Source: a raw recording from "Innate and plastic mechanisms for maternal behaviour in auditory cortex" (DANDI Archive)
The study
The authors image calcium in excitatory or inhibitory neurons of the auditory cortex of female mice while playing tones, recorded pup distress calls and calls morphed in tempo. They ask how much of the cortex's sensitivity to pup calls is innate and how experience with pups and oxytocin shape it.

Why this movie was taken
It is one of many recordings across mice, cell types and sound sets, not chosen for what it shows. Mouse EV44 (C57BL/6) is a virgin female co-housed with a mother and litter. Two-photon imaging in vivo, left auditory cortex; one grey panel shows a calcium indicator (type not recorded) in inhibitory neurons, brighter as calcium rises with firing. Pup calls were played; sound times are not stored. The session name lists j1a, j8a and j3a, probably the calls; the notes class j1a and j3a as non-prototypical and do not class j8a. The clip lasts 58.62 s (230 frames, about 3.9 per s), from raw frames 820-1053 of 1220. A 5-frame running mean (1.3 s) and slight smoothing blur fast changes; contrast is fixed; motion and bleaching are uncorrected. Fine flickering grain is photon noise. Scale not recorded; the picture may be rotated or mirrored.

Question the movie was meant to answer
Do inhibitory neurons in the auditory cortex of a pup-experienced virgin change their activity during pup-call playback, and which cells?

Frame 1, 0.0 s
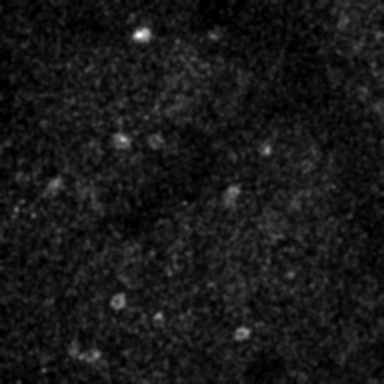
The system is a sparse network of inhibitory neurons in the auditory cortex of a virgin mouse living with a mother and litter. These cells are a minority in cortex: about a dozen somata stand out here, separated by tissue whose excitatory neurons are not labelled. The faint haze between them is probably their dendrites and axons plus out-of-focus cells, and the darker patches may be blood vessels.

In auditory cortex generally, sound drives interneurons through thalamic and local excitatory input. Spikes open calcium channels, the indicator brightens, and the GABA released controls the timing and strength of excitatory firing. Other work suggests that pup experience and oxytocin shift this balance of excitation and inhibition. The experiment asks which interneurons change their calcium when pup calls play.

For now the population looks mostly quiet, but one frame gives no baseline. Several cells, including two in the lower half, are rings, because the indicator fills the cytoplasm and is largely kept out of the nucleus, as expected of healthy cells. One soma near the top is far brighter, and the left cell of the central pair outshines its ring-shaped neighbour. Either could be firing, or simply hold more indicator or sit better in focus; only later change can tell.

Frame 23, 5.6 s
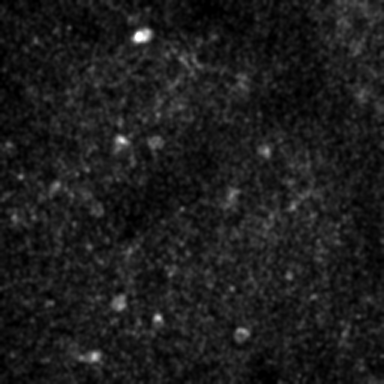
One interneuron, the left cell of the central pair, probably fires a burst: its signal doubles by about 2 s, then falls below its starting level by 3.8-4.6 s. This rise and fall suggests spikes opening calcium channels, followed by pumps and buffers clearing the calcium. The top soma also gains over those 2 s while the right central neighbour fades, so a small change in depth could contribute. The cell right of centre brightens later and more weakly, near 3.5 s.

Around the peak, a thin straight process shows up on a line leading away from near the left cell. It may be its own dendrite carrying calcium, but a continuous link is not visible.

From about 5.1 s the network begins a different, shared change. The haze of dendrites and axons brightens in every part of the field, by about 15% at 5.6 s, as the top soma, the central pair, the lower-left cell and the bottom-left cell gain. A shift in depth could sharpen single processes near the top, but would not easily raise the haze everywhere, so a common auditory or arousal input is likely. Without sound times, neither event can be called call-evoked.

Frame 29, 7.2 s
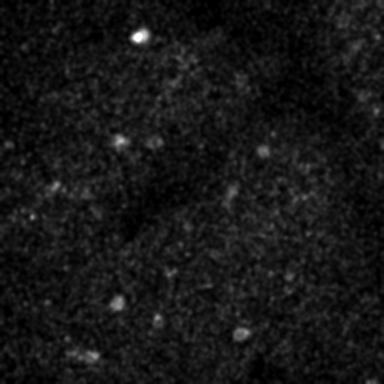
The inhibitory network completes a shared rise and fall, the first population-wide event of the clip. The haze of neurites peaks near 5.9 s, about a sixth above its level at 4.6 s, in all quarters of the field, and is back slightly below that level by 7.2 s. The top soma, both central cells, the lower-left cell, the bottom-left cell and the small lower soma crest at 5.9-6.7 s. Common input from sound or arousal, with calcium entering many somata and dendrites and then being cleared, fits this two-second course. The cell right of centre and the bottom-right cell hardly take part, which argues against a general change in illumination.

Depth may still contribute. The right central cell passes from filled to a clear ring and then dims, as expected if the plane cuts through its nucleus and moves on, and fine neurites near the top, including one curving down toward that cell, sharpen until about 6.7 s and then fade with the haze. A sound can itself make a mouse twitch (PMC13326863), so movement and activity could come together.

The left central cell's second peak is smaller than its first and belongs to this shared event, unlike the first.

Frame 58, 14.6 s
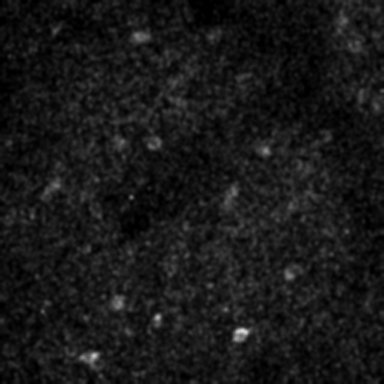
The brightest interneuron, near the top, loses most of its signal: it dips at 8.4 s, recovers by 9.7 s, falls between 10.8 and 12.0 s and stays low. This rules out high indicator content alone as the reason it stood out. Firing may have stopped and calcium been cleared, but the left central cell dims and recovers at nearly the same times. Shared input could couple the two cells, yet a change in depth is at least as likely: by 14.6 s the top soma looks flatter, the right central cell is a clear ring, and another ring-shaped soma appears at the lower right. The central pair thus shows that a depth change can dim one cell while sharpening its neighbour.

The bottom-right ring cell roughly doubles in brightness near 14 s, with its dark nucleus still visible. The bottom-left cell, the right central cell and the haze rise briefly with it, the haze by less than a tenth, and the haze has already returned by 14.6 s. So short a shared change suggests a brief movement or a brief common input more than a burst in this one cell, though firing remains possible. Its later decay will help decide.

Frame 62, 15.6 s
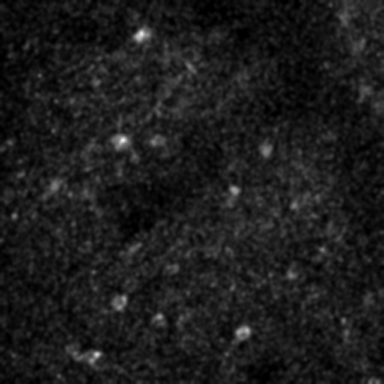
The interneurons begin another shared brightening, while the imaged plane probably slides back toward its earlier depth. The haze between the cells gains about a tenth across the field between 15.1 and 15.6 s, and the left central cell climbs from faint to bright, with short processes above and below it. Common input could raise calcium in many cells and neurites at once.

Depth explains other changes better. The top soma goes from flat and dim to compact and bright, the right central cell loses its ring, the lower-left cell gains one, and fine neurites sharpen near the top; calcium alone would not reshape so many cells. This makes depth the better explanation for the top soma's earlier loss, rather than firing that stopped. The 1.3 s averaging would turn even an abrupt change into this steady climb.

The bottom-right cell loses its peak by about 15.1 s, then shows a rounder ring and a thin process. Its signal fell about as fast as the averaging allows, so the original event lasted well under a second. That is short for a burst followed by calcium clearance and favours a brief movement, without excluding firing.

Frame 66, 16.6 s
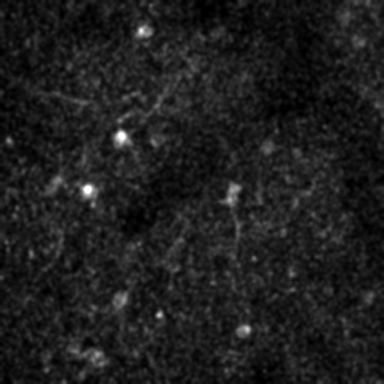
The network reaches a second shared peak just as the animal's brain shifts under the microscope. The haze of neurites is brightest at 16.1-16.4 s, about a quarter above its level at 14.6 s and in every quarter of the field, roughly ten seconds after the rise at 5.9 s. The left central and lower-left cells crest with it. Repeated auditory input or arousal could drive such a return, and either can come with a body movement.

Movement is clear here: several cells shift the same way, and a soma below and left of the central pair goes from almost invisible at 15.6 s to one of the brightest by 16.6 s, with a short process beneath it. Thin neurites sharpen above the left central cell and at the left side, a soma right of centre becomes two-lobed with a long process running down from it, and the right central cell and the soma farther right fade.

The haze is thus better explained by calcium, and the new soma and reshaped cells by depth. The new soma could also be firing; whether it fades alone or with its neurites should help.

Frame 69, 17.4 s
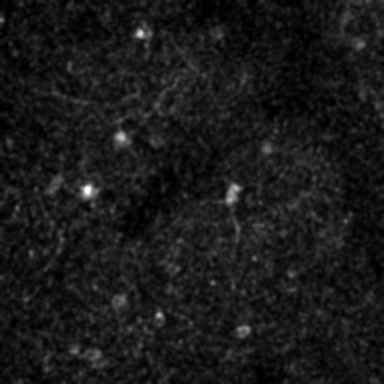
The shared brightening ends and the two brightest interneurons part ways. The haze falls from a quarter above its level at 14.6 s to almost that level by 17.4 s, as expected if calcium is being cleared from many fine neurites. The left central cell holds its signal until about 16.9 s, then loses much of it by 17.4 s, while the soma below and left of it stays bright and only its short process weakens. A single burst shared by both cells, ending together, therefore fits poorly, though calcium could be clearing from one while the other keeps firing.

Depth is still a strong rival for the left cell's loss: the short neurite just above it fades too, and elsewhere the bottom-right cell regains a dark nucleus, the top soma narrows, one lower-left soma pales and a different thin neurite appears near the top. The plane is probably still drifting, slowly enough that the two-lobed soma and its descending process persist. The test I set at 16.6 s remains undecided, because the new soma has not yet faded.

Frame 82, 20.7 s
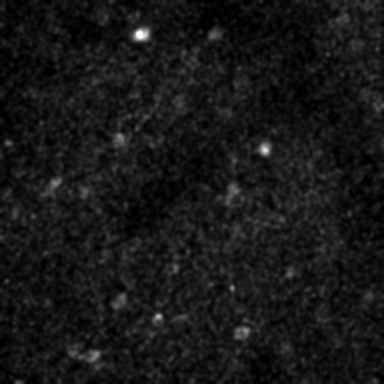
The imaged plane probably slides back out of the layer it had entered, while the left central interneuron may add a burst of its own. The soma below and left of it drops sharply by 17.9 s and is almost gone by 20.7 s. The two-lobed cell's descending process disappears at about the same time, and its soma fades more slowly. The top soma brightens to a peak near 19.2 s and has lost part of that gain by 20.7 s. These cells reverse their changes from 15.6-17.4 s, so depth now explains the lower-left soma's brief appearance better than a burst.

The left central cell brightens to a peak near 18.4-18.9 s and fades by 20.7 s, resembling calcium entry and clearance. However, nearby neurites sharpen and fade with it and the top soma peaks at nearly the same time, so defocus or shared input remains possible.

As it fades, the soma right of centre brightens from 19.7 to 20.7 s, while the bottom-right cell changes little. Firing could explain this rise, but that soma had faded when the plane moved, so refocusing is equally plausible.

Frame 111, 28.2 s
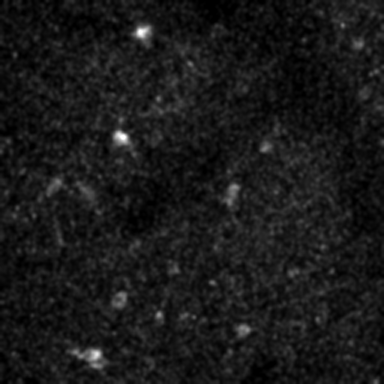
The lower-left ring cell is the main candidate for activity before the plane moves again. Its signal roughly doubles between 20.7 and 22.8 s and stays high until about 26.9 s, while its dark nucleus disappears, returns and disappears again. A depth change can hide or reveal a nucleus, but brightness that persists through these changes favours sustained calcium. The rest of the network is fairly steady, with only a weak rise of haze near 26 s, about ten seconds after the last strong one. The soma right of centre lost its peak by about 22 s, when clearance or defocus could both explain it.

From 26.9 s the left central interneuron brightens strongly, with short processes above and below it by 28.2 s, and the bottom-left cell gains too. Shared firing is possible. However, the cells shift together, an oblique process and a thin neurite appear to the left cell's lower left, the lower-left cell returns to a clear ring and the soma right of centre dims. That soma also faded when the left cell gained at 16.6 s, so the plane may have moved in a similar way. This weakens the case that the left cell's late gain is purely a burst. No response can yet be tied to a call.

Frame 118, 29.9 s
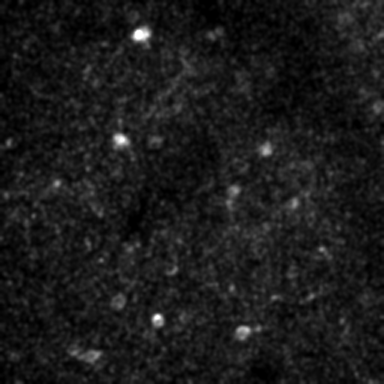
The imaged plane probably shifts again, and two lower interneurons brighten one after the other. The bottom-right cell gains strongly to a peak near 29.4 s and starts to weaken by 29.9 s, when it shows a ring and a short side process. The small lower soma, a small spot at 28.2 s, widens into a ring with a dark nucleus by 29.2-29.4 s, then brightens strongly by 29.9 s with little further change in size. The ring's appearance is best explained by depth. The later gain could be calcium entering during spikes, or the plane moving from the nucleus into bright cytoplasm; whether the soma dims while keeping its shape should help decide.

Elsewhere, the oblique process and thin neurite at the left fade, the bottom-left cell loses signal along with its attached process, and new neurites and a small soma appear at the lower right.

The left central cell stays bright throughout, while the soma right of centre recovers. The two therefore do not always trade places, so the recurring combination I cited at 28.2 s was weaker evidence against bursts than I suggested.

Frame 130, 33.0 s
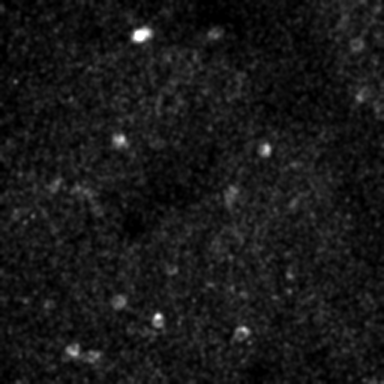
At least five separated interneurons brighten together here, a strong hint of shared firing. The soma right of centre rises sharply by 30.5 s, when the left central cell, the small lower soma, the top soma and the fainter soma beside it are also gaining. All are high near 31 s, and the haze of neurites crests with them. Common auditory input or an arousal signal could drive such a burst. It comes only about four seconds after the weak rise near 26 s, so it does not fit the ten-second spacing of the earlier haze peaks.

By 33.0 s the cell right of centre, the left central cell and the small lower soma have weakened, while the top soma stays high. Their decline coincides with a probable depth change: the lower-right neurites disappear by about 32.0 s, the bottom-right cell turns from filled to ring-shaped, and faint somata emerge at the upper right. The small lower soma dims but also regains a dark nucleus, so it fails my test of dimming while keeping its shape. The rise is therefore better evidence for firing than the fall.

The bottom-left cell's "attached process" now resolves into a rounded, ring-like body, so it is probably a neighbouring soma.

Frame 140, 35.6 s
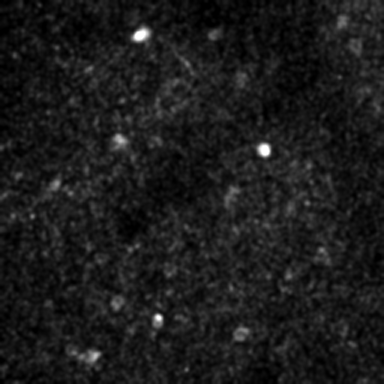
The interneuron right of centre probably fires on its own here, the strongest single-cell candidate so far. Its soma changes little until 33.8 s, brightens through 34.3-34.8 s and is still very bright at 35.6 s. Over the same period the top soma dips near 34.3 s and recovers, and the left central cell and small lower soma also weaken, then partly recover. A depth change could explain those dips, but the right-hand cell gains both while the others dim and while they return, and the field hardly shifts sideways. Sustained spiking, with calcium entering faster than it is cleared, would fit. Its outline also goes from uneven to round and filled, so refocusing may add to the gain.

A small depth change remains likely: in the bottom-left pair one soma fades as its neighbour brightens, and a thin neurite sharpens near the top by 35.1-35.6 s. At 35.6 s the haze is also about a tenth brighter than at 34.8 s, and several somata are rising, so another shared event may be starting. The cells I grouped near 31 s diverge before it, so they are not tightly coupled, though that does not exclude a shared earlier response.

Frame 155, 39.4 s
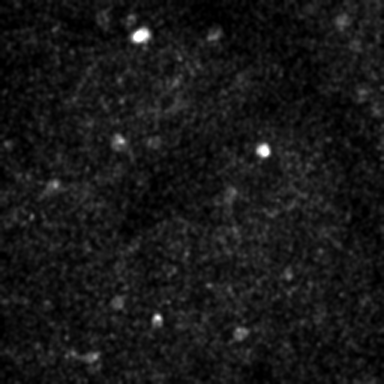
The whole inhibitory network brightens together near 36.3 s, the clearest population event so far. The haze rises to about a quarter above its level at 34.8 s in every part of the field and is nearly back by 37.4 s. The top soma, the soma beside it, the small lower soma, the bottom-left cell and both central cells gain with it, while the bottom-right cell does not. This comes about ten seconds after the weak rise near 26 s and twenty after the peak near 16 s. Such regular spacing suggests a repeated drive, probably the call playback, though no sound times confirm it. The field barely shifts sideways, so calcium entering many somata and neurites fits better than movement alone.

The interneuron right of centre stays high for nearly four seconds and adds its own time course: it peaks with the others, dips near 37 s, then climbs to its brightest at about 38.6 s. Around 6 s the right central ring and the fine neurites looked much as they do at 36.3-36.9 s, yet the right-hand cell was far dimmer then, so depth alone is unlikely to explain its gain. Its centre is saturated, which hides smaller changes.

The left central interneuron crests again near 38 s and fades by 39.4 s. Its neighbour nearly vanishes at 38.1 s, so depth still changes.

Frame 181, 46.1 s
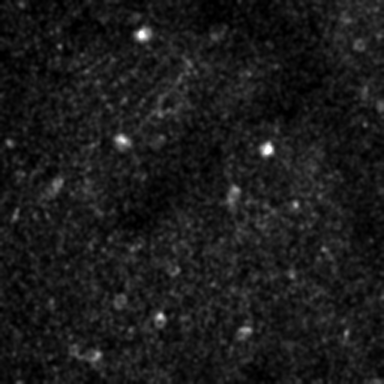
The interneuron right of centre finally shows the decline missing from its long bright episode. Its soma dims from 39.4 s through 41.7 s to a pale disc by 42.7 s, staying roundish. Calcium clearance over two to three seconds after spiking stopped would fit. The top soma, the soma beside it, the left central cell and the small lower soma also fall over the first part of this period, so the end of a shared episode or a depth change could contribute.

The left central cell nearly vanishes at 40.4 s, then rebounds to a peak near 42.5 s together with the small lower soma, while the right-hand cell keeps falling. These cells therefore separate again; neurites sharpen near the left cell by 41.7-42.7 s, so depth may help.

At 45.1 s both main cells are dim. By 46.1 s the right-hand cell has more than doubled and the left one is bright, as the haze begins to rise across the field and a branching neurite sharpens above the central pair. Another shared burst may be starting, about ten seconds after that near 36.3 s. Small rings or spots become clearer at the upper right, lower centre and beside the two-lobed cell, and calcium alone would not reveal dark nuclei, so the plane is moving as well.

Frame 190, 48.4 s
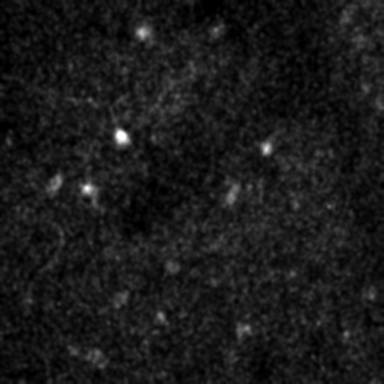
Both main interneurons and much of the network reach a shared peak near 47 s. The cell right of centre saturates at about 46.8 s, nearly as bright as at 38.6 s, and the left central cell climbs to its brightest so far at 47-48 s. The soma beside the top cell, the small lower soma, the top soma and the haze crest with them, the haze about a fifth above its level at 45.1 s. This again comes about ten seconds after the last strong event, so a regularly repeated input, probably the call playback, fits better than chance coincidence. The neurites near the left cell resembled this view near 19 s, when the right-hand cell was faint, which favours real firing in it now.

A process running from the left cell's lower side becomes clear at 46.8-47.6 s and appears joined to the soma. It is probably a dendrite, and calcium entering both during spiking would fit, although the right central cell fades and a neurite near the top sharpens, so depth contributes.

After 47.6 s the plane shifts. The dendrite and the branched neurite fade, the top, right-of-centre and small lower somata dim, and a curved neurite appears at the left. The soma below and left of the central pair returns with its short process, much as at 16.6 s, supporting a recurring plane. The left central soma stays bright through this shift, so sustained calcium is possible.

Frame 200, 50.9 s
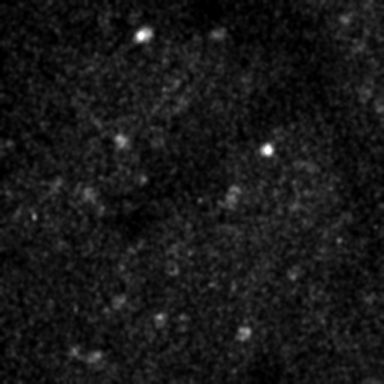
The imaged plane probably passes deeper into the recurring layer and slides back, while the left central interneuron may be clearing calcium from its earlier burst. The soma below and left of it peaks near 48.9-49.1 s as a beaded neurite and an oblique one sharpen nearby, then is nearly lost by 50.9 s. The top soma and the one right of centre recover as it fades, and the lower cells regain clearer outlines, so depth explains most of these changes.

The left central cell drops sharply by 49.1 s while the lower-left soma is still bright, the same order as at 17.4 s, which favours depth for this loss. Then, however, it brightened again as the plane slid back; now it stays dim while the top and right-hand somata return. That difference modestly supports firing near 47 s, although a small soma newly visible below the central pair shows that the plane has not returned to exactly the same place.

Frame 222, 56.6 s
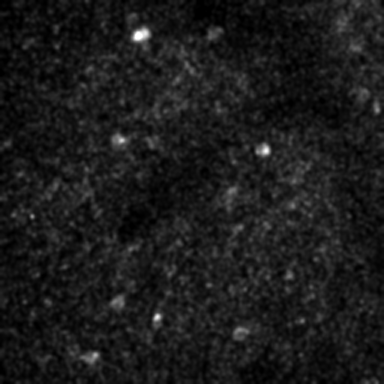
The interneuron right of centre probably fires a burst of its own, then clears calcium as the plane shifts. Its soma is larger and brighter at 52.0 s, when the top soma and left central cell are no brighter than at 50.9 s and the haze is low, so the gain is largely its own. It is still bright at 52.7 s and falls through 53.8-54.8 s, a plausible pace for calcium clearance after spiking.

Depth contributes to the fall: its outline narrows and becomes uneven, the top soma dims over the same period, and the small lower soma changes from a faint body to a compact bright spot.

From about 55.8 to 56.6 s the network brightens together again, about ten seconds after the peak near 46.8 s. The haze gains over a tenth across the field, and the top soma, the soma beside it, the small lower soma, the bottom-left cell and the cell right of centre rise. The right-hand cell returns only partly while the top soma recovers fully, which modestly favours real clearance before it, although its brightness is now off-centre and a neurite has sharpened near the top. The left central cell gains little, so cells join these repeated events to different degrees.

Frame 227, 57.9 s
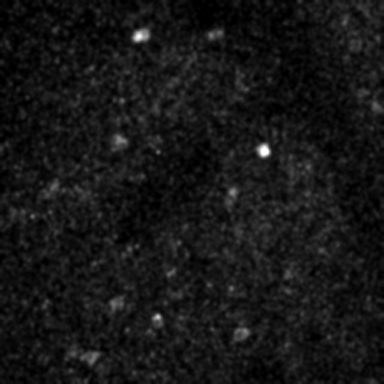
The interneuron right of centre brightens again, either by firing or by returning to focus, while most of its neighbours hold steady or weaken. Its soma changes little until about 57.1 s, then goes by 57.6-57.9 s from an uneven, off-centre glow to a round, saturated disc. Over the same second the left central cell, the bottom-left cell and the haze of neurites fade, and the top soma dims slightly, so this gain is not population-wide.

A burst would load this cell's cytoplasm with calcium. However, the small lower soma changes from a compact spot toward a ring and the two-lobed cell becomes better defined, so the plane is moving too. This cell also rounded out as it brightened near 35 s. Its incomplete recovery at 56.6 s may therefore have been an off-centre cut through the soma, which weakens my case for calcium clearance there. It remains a good candidate for changing activity, but nothing ties it to a call.

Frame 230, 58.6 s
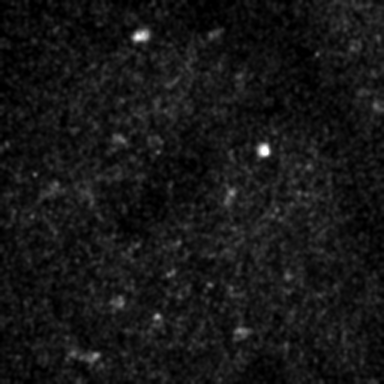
The interneuron right of centre keeps its high signal to the end while the imaged plane probably drifts a little further. Its soma stays round and saturated from 57.9 to 58.6 s, so calcium could still be high after spiking, but there is no clearance phase to separate firing from better focus, and saturation could hide a small decline.

Depth better explains the other changes. The bottom-right cell loses its dark nucleus and flattens, the small lower soma shrinks toward a spot, the right central cell shows a faint ring as its left neighbour dims, and the soma right of the top cell narrows and fades. The top soma holds steady.

Over the whole clip, the network shows two kinds of change. The haze and several somata rise together about every ten seconds, near 5.9, 16, 26 (weakly), 36, 47 and 57 s, which suggests a response to repeated playback or to the arousal and movement it causes. The cell right of centre and the left central cell join some of these events, peaking together near 31 and 47 s, but also brighten alone. Without motion correction and sound times, neither cell can be called a pup-call responder.

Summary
The system is a sparse network of cortical interneurons. Sound or local excitation can make them spike, calcium then enters and brightens the indicator, and the GABA they release restrains other neurons. That circuit role is known from other work; this movie shows only calcium and anatomy.

The network brightened as a whole about every 10.2 s: the haze of neurites rose across the field near 5.9, 16, 26 (weakly), 36, 47 and 57 s, by 6 to 24% of its usual level, and several somata rose with it. Five cells also brightened together near 31 s, outside this rhythm. The left central interneuron peaked near 2, 16, 19, 28-31, 38, 42.5 and 47-48 s. The cell right of centre was bright near 31 s, from about 34.5 to 39.4 s, near 47 s, near 52 s and from 57.6 s to the end. The lower-left ring cell stayed bright from about 22 to 27 s.

The imaged plane also moved. A soma below and left of the central pair appeared with neurites near 17 s and again near 49 s, each time just after a shared rise. Depth probably also explains the top soma's dimming around 12-14.6 s.

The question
Probably yes, inhibitory neurons changed their activity during playback. The ten-second rhythm is the best evidence. It is stronger still in this mouse's recording with prototypical calls and is seen in another co-housed virgin, and these rises fall at nearly the same point of a 40-frame cycle counted from each recording's start. A fixed playback schedule would explain that; spontaneous activity would not easily do so. The rhythm was not clear in every recording, and sound times are missing, so the link to calls is an inference and no particular call can be named. The rises could also include arousal or sound-triggered twitches, which tones evoke in mice (PMC13326863).

Among single cells, the one right of centre is the strongest candidate for changing activity, followed by the left central cell. When the fine neurites looked most alike, the right-hand cell was about three times brighter at 36.3 than at 6.1 s and about five times brighter at 47 than at 19 s, so depth alone is unlikely to explain it. Neither cell followed every cycle, so neither can be named a call responder.

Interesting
1. The haze and many somata rose about every ten seconds, with unequal size and different cells joining each time. Changing arousal, different calls or adaptation could vary the response. Confidence in the rhythm is high, in a link to playback moderate. Sound times with pupil and face tracking would test it.

2. The right-of-centre interneuron followed some shared events but also brightened alone, at 34-35, 52 and 58 s, and stayed high for over four seconds from 34.5 s. This could be sustained firing driven by its own inputs. Confidence is moderate, because focus may add to each gain. A second, calcium-independent fluorophore would separate the two.

3. The plane shift that revealed the lower-left soma followed shared rises near 16 and 47 s but not those near 6, 36 or 57 s. Sound or arousal may sometimes make the animal move. Confidence is low. Filming the body during playback would show whether movement follows the sounds.

